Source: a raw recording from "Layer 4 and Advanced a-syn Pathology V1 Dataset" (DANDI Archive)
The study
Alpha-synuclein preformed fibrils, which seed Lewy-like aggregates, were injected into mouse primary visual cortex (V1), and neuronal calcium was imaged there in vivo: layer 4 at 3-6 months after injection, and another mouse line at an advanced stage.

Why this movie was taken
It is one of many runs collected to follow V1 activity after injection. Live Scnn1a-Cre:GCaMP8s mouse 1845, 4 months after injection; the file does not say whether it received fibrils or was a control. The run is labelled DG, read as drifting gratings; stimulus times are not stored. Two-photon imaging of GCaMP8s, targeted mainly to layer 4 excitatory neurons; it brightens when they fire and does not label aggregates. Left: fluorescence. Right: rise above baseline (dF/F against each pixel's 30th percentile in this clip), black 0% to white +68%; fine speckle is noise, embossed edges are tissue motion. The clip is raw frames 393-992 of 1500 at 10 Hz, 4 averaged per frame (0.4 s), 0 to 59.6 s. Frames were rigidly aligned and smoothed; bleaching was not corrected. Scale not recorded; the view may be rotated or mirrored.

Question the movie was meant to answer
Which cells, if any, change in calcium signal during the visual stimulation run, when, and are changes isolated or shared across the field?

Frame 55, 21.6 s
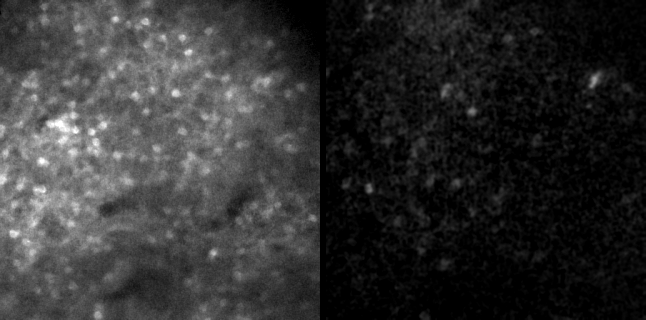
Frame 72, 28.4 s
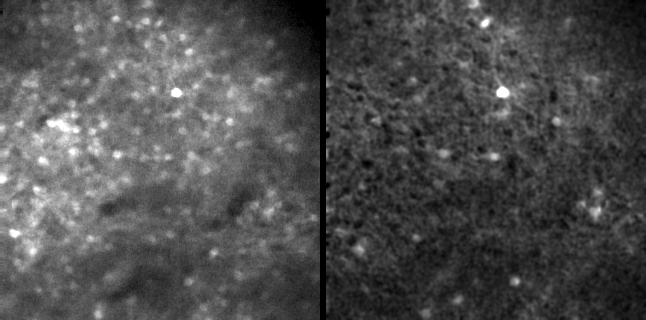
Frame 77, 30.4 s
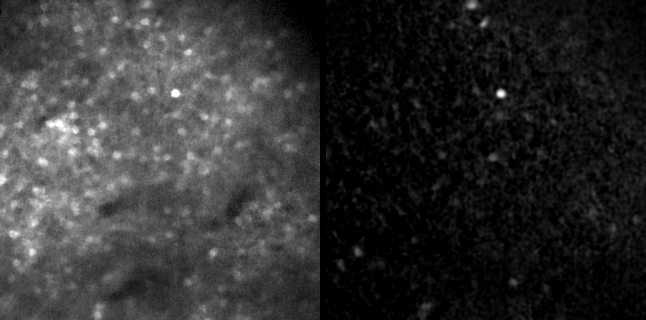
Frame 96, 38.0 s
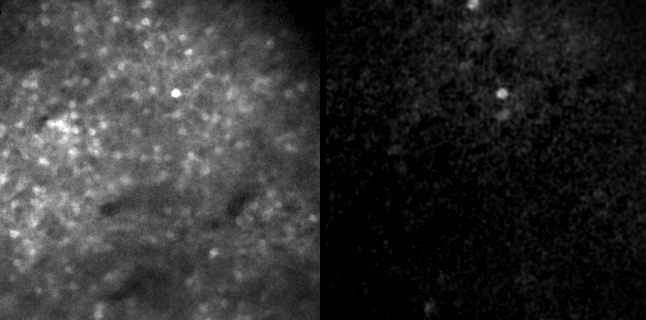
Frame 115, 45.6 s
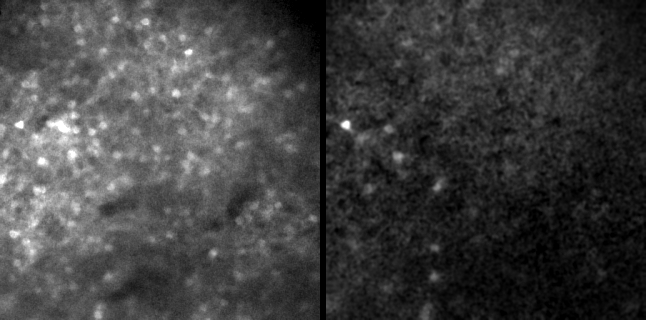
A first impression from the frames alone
A scattered ensemble switches on and off together across two bouts lasting several seconds. Seen: the upper-central neuron and the neuron below the cluster are both raised at 28.4, 28.8, 30.4, 32.0 and 34.0 s, both faint or absent at 35.6 to 37.2 s, both bright again at 38.8, 40.8 and 42.4 s, and both low by 44.0 s. The soma between them follows at 28.8, 32.0, 34.0, 38.8, 40.8 and faintly 42.4 s. A lower-central soma joins weakly at 28.4 to 32.0, 38.8 and 40.8 s. The notes described these cells separately as firing in turn. Inference: they may form a co-tuned or state-dependent ensemble, and the long bouts outlast single 4 s cycles. The match is imperfect: the upper-central neuron returns first, at 38.0 s. Two bouts could coincide by chance.

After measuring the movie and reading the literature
Three scattered visual-cortex cells light up together twice
In one mouse, three widely spaced nerve cells in the visual cortex brightened together in two bouts lasting several seconds, far more in step than chance predicts, but what drove them is unknown and nothing links it to disease.

The first reader saw three separated neurons brighten together in two bouts. This holds for 3 of 3 cells in 2 of 2 bouts. With gamma undone and local neuropil subtracted, all are raised at about 29-34 s, low at 37.2 s and raised again at about 38.4-42 s. The upper-central cell begins earlier, and two cells dip within bout 1, so they do not switch perfectly together. Pair correlations are 0.83-0.87 at zero lag, against at most 0.56 when one trace is shifted. A search of all triplets among 83 active ROIs returned these three cells, and none of 1000 surrogate sets matched them. The weak fourth cell is not reliably a member.

Could the recording make this? Motion is under half a pixel and unrelated, and 85 inactive somata are flat while the trio rises by about 0.2. Frame averaging and smoothing cannot link cells over 85 pixels apart. One result goes against a clean reading: background texture follows the trio (r -0.71) even 40 pixels away from the cells. Removing it leaves the trio correlated at 0.60-0.62, well above shifts (at most 0.26), but shrinks the bouts. Shared neuropil activity or a small focus change may therefore contribute.

The cause is untested, because stimulus, running and pupil records and the mouse's treatment are missing. The field pulses at 4.0 s, probably the grating cycle, but the trio has no clear 4 s modulation and bout onsets are about 2.5 cycles apart. Against this, population patterns recur weakly at 36 s, nine cycles, just above chance, so tuning is a strong rival. Other cells have similar patterns in the two bouts (r 0.68), which suggests a wider change of state, but against equally spaced windows this is only marginal (p 0.013-0.067), and quieting of other cells fails in raw traces. I give shared state with visual drive about 50% and tuning about 34%. The reader's 'co-tuned or state-dependent ensemble' is partly supported: coordination is seen; mechanism and lasting membership are not.

Tight triplets of the same kind pass p<0.05 in 4 of 5 other movies after removing the population mean, but only one strongly; the same cells could not be found in two other runs of this mouse. The record reports nothing similar. Coactive V1 groups are well established, nearest being PMC8376248; what remains new is one example from a layer 4 targeted line. No link to synuclein is supported.

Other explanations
1. Shared stimulus tuning: about 34%. For: 4.0 s is the largest field peak in 5 of 6 movies, read as the stimulus cycle (inference); population pattern similarity peaks at 36 s (nine cycles) even without the trio, 0.094 vs null 95% 0.091, just above, matching the small A/C rise at 2.4 s and bout 2 at 38.4 s. Against: onsets half a cycle apart, no 4 s fold, weak similarity of the other cells at the two bout onsets (0.31, sd 0.21). It can combine with state. Needed test: stimulus times; not available.
2. Axial or focus shift, or shared background leaking into the traces: about 8%. For: the background component, which does not vanish 40 px from the cells, so my idea that it is these cells' own processes is not supported. Against: trio correlation survives its removal (0.60-0.62), 85 inactive somata are flat, A's onset takes one frame, bout and gap structure correlate at 0.99.
3. Chance coincidence of independent bursty cells: about 3%; 0 of 1000 surrogates, but only two large bouts exist.
4. Optical crosstalk: about 1%; cells are over 85 px apart.
5. Fibril-induced abnormal synchrony: about 4%; untestable, no treatment label or control.

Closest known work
Nearest, opened at passages: PMC8376248, Long-term stability of cortical ensembles. Same: two-photon, awake mouse V1, small coactive groups in spontaneous and grating-evoked activity tested against chance; single neurons related positively or negatively to locomotion. Differs: layer 2/3, behaviour and stimulus known, many days. Left as new: only this example, in a layer 4 targeted line, with bouts of about 4-8 s.
PMC11015011 (opened at passages): V1 on- and off-groups under gratings; differs - layer 2/3, 2 s stimuli, ensemble responses 1.61 s.
PMC5030095 (opened at passages): layer 4 excitatory cells modulated by locomotion; differs - per-cell measure, no recurring groups.
PMC8643497 (opened at passages): fibril-seeded mice, pairwise correlations raised during whisking and unchanged when stationary; differs - somatosensory layer 2/3, 9 months, striatal seeding, controls.
PMC4040453 (opened at passages): signal and noise correlations in V1 of mice anaesthetised with isoflurane.
PMC4338011 (not opened, abstract only).

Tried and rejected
In-plane motion and field brightness as cause. Clipping of the brightest cell (annulus). Post-hoc selection. Background component as whole cause (correlation survives, amplitude shrinks). Background component as the trio's own processes (still -0.71 at 40 px). A fixed 4 s trio response. A broad state switch as a shown fact (marginal). A common stimulus clock tied to run start: inconclusive. Finding the cells in the two other same-mouse runs. Two searches were refused, allowance spent.
Processing: each frame averages 4 raw frames, so lags under 0.4 s cannot be read, and averaging and 0.5 px smoothing cannot link cells over 85 px apart. The right panel's per-pixel percentile and whole-field pulsing make cells look switched on or off together; traces from the left panel with ring subtraction keep the bouts. The 60 s excerpt limits the count to two large bouts and cannot show stability.

